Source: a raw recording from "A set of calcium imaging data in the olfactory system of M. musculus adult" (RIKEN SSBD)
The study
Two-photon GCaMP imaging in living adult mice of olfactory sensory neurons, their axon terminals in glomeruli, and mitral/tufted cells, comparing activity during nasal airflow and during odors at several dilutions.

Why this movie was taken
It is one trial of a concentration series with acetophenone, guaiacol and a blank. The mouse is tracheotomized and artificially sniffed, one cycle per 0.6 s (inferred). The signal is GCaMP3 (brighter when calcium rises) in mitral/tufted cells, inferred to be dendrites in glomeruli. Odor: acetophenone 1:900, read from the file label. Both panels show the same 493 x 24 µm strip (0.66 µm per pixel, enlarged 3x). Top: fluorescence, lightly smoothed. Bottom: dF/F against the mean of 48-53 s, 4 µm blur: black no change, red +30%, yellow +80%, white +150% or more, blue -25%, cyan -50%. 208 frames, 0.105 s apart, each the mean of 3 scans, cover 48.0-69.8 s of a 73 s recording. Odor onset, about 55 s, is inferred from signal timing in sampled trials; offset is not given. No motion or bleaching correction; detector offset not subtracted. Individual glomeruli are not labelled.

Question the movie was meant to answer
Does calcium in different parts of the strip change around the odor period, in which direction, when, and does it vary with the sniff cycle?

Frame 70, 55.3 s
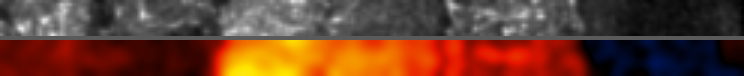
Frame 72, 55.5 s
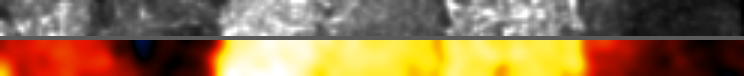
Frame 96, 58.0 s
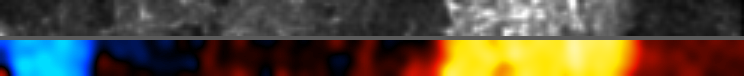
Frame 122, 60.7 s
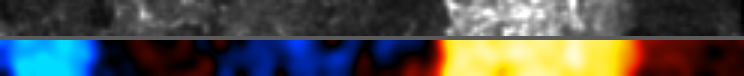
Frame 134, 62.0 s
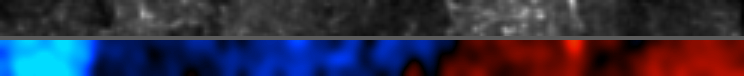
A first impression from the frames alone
A tonically bright, sniff-locked region is pushed into a low-calcium, rhythm-free state that lasts beyond the movie. Frames: calcium pulses by about 15% either way before the odor, rises to about 43% near 55.7 s, then collapses to 44-48% below its mean. It stays there to 69.8 s without visible sniff pulses, although other regions show that sniffs continue. Fine bright structures fade in place, so much of the resting fluorescence was probably calcium-dependent, reflecting ongoing activity. Earlier notes report the suppression at 1:2700 but not in the blank. Inference: the odor may act as an antagonist or inverse agonist on a basally active receptor, with lingering ligand. Other options are lasting presynaptic or lateral inhibition, or a circuit with two stable states switched off by the initial surge. A plateau with no trace of recovery over about 12 s distinguishes this from ordinary adaptation. Part of the area sits at the display floor, and the unsubtracted detector offset makes the true fractional loss uncertain and probably larger.

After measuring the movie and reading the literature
Strong odor silences one highly active smell channel
In one mouse, in both acetophenone trials opened, an already active patch of olfactory-bulb dendrites was briefly excited and then fell silent while the odor was still on, losing at least 95% of its response to each sniff and not recovering before filming ended; the cause was not tested.

The mechanism could not be tested: sensory input, odor timing and recovery after 70 s are not in these files. What is seen is one region in one mouse, with one trial per dose.

The left end of the strip (region A), probably one glomerulus, is bright and pulses with each artificial sniff (21% of its mean). In 2 of 2 acetophenone trials it surges (+62% at 1:900, +44% at 1:2700), drops below rest within about three sniffs, and settles near -71% in linearised display values; depending on the unknown black level the true figure may lie between about -44 and -78%. All 24 sub-blocks agree. At 58-61 s 3-5% of the sniff pulse remains; after 62.5 s none is distinguishable, in a test that finds an injected 5% pulse every time. No recovery is seen by 69.8 s, about 8 s after the inferred offset. Neighbouring tissue stays in register, and scan averaging leaves other regions' rhythms visible. The collapse is absent in 3 of 3 trials without acetophenone.

Sniff amplitude follows baseline across all five trials and reaches zero near the silent level, which supports the reader's view that the resting signal was mostly activity.

I favour overdrive (about 55%). Excitation precedes silence; C and D show milder versions; C rebounds later at the stronger dose; and guaiacol 1:100 gives A a surge and a recovering undershoot. Conway et al. (PMC11633753) described this in the glomerulus most sensitive to an odor: burst, fall below baseline, delayed rebound, also in sensory terminals, modelled as depolarization block. So the reader's claim that lasting silence sets this apart from known adaptation does not hold.

Several measurements disagree with me. The stronger dose gave a larger peak and later fall. Acetophenone's surge is not A's largest once baseline is subtracted (0.20 and 0.14, against 0.25 for guaiacol 1:100). Guaiacol 1:8100 suppresses A by 15% without a surge and gives a +44% offset response, so inhibition without overdrive occurs here. A's rise in the blank, which might show sensitivity to traces, is missing at guaiacol 1:8100. A never rebounds on film.

Inhibition in the bulb is the main rival (25%), though A is not released when the strongly active region E falls. Antagonism or inverse agonism, the reader's lead idea, must explain the preceding surge (9%).

Left as new is narrow: acetophenone, and loss of at least 95% of an airflow-driven rhythm outlasting the odor. The likely source paper could not be opened and may plot this trace. Imaging sensory terminals in A, across much lower doses and for over a minute, would decide.

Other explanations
Inhibition within the bulb, presynaptic or lateral (25%). For: guaiacol 1:8100 suppresses A without a surge, with rebound; sensitive glomeruli are most inhibited in a published model. Against: when E falls from 0.55 to 0.15 at offset, A is not released but drops further, 0.108 to 0.098, and the same at 1:2700. Lasting inhibition is not excluded.
Antagonist or inverse agonist at a basally active receptor (9%). For: lasting loss of basal and sniff signals. Against: a surge comes first in 2 of 2 trials, though a second input could cause it.
Two-state circuit switched off by the surge (3%). Against: guaiacol 1:100 gave a larger surge (dF 0.25) without switching A off; its absolute peak was lower.
Intrinsic mitral/tufted mechanism: depolarization block or afterhyperpolarization (7%). A blocked dendrite would be expected to keep high calcium (inference).
Focus shift, bleaching, display floor (about 1%): checks.
GCaMP3 nonlinearity may hide small transients at low calcium: it limits the claim to calcium signal, not spiking.

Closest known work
NEAREST, PMC11633753 (opened), Conway et al. 2024. Same: two-photon imaging of mitral/tufted glomeruli in urethane-anesthetized mice; the most sensitive glomerulus switches at high concentration to a burst, falls below baseline (adaptation index 1.15), and rebounds long after offset with a dose-dependent delay; also in sensory terminals. Differs: ethyl tiglate and hexyl acetate, GCaMP6f, no artificial sniffing; the passages read report no sniff-locked pulses. LEFT AS NEW: acetophenone, and near-complete loss of the airflow-driven rhythm for about 8 s after odor, in one region.
PMC13066794 (opened): long-lasting suppression of odor-excited mitral/tufted glomeruli after offset, acetophenone included; here suppression starts during odor.
PMC11908152 (opened): non-monotonic outputs in sensitive glomeruli, explained by inhibition and said not to be rapid adaptation.
PMC13116878 (opened): stable, partly airflow-driven basal map.
PMC7335155 (opened): mixture antagonism in sensory neurons.
PMC5890244 (opened): acetophenone is an M72 ligand; A's receptor is unknown.
PMC4585128, PMC8474650, PMC5517565 (openings only): glomerular adaptation. PMC6666444 (Lecoq 2009): not available.

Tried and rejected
Raw-data processing: each frame averages 3 scans (0.105 s), still 5-6 frames per sniff, and the same averaging shows the rhythm in other regions and before odor, so it did not create the loss. The excerpt ends at 69.8 of 73 s, so recovery later is unknown. dF/F clipping and the unknown offset alter the size, not the sign. There is no projection over depth; a whole-plane shift is rejected by region B, a purely local one is very unlikely because A's residual pattern correlates 0.81 with its earlier pattern.
Clock or airflow failure: rejected, other regions pulse. A nominal 95-px shift from registering A+B together is an artefact of A dimming; B alone gives 0.1 px.
Corrections to my first draft: 'to noise within the odor' was too strong (2.9-4.6% of the pulse remains at 58-61 s), and 'largest surge of any trial' holds only for absolute peak, not for dF.
Between-trial baselines needed rescaling on six regions (factors 1.00-1.67), and differences in depth remain possible. Not possible here: input imaging, pharmacology, stimulus timing, lower doses. Literature search limit reached.

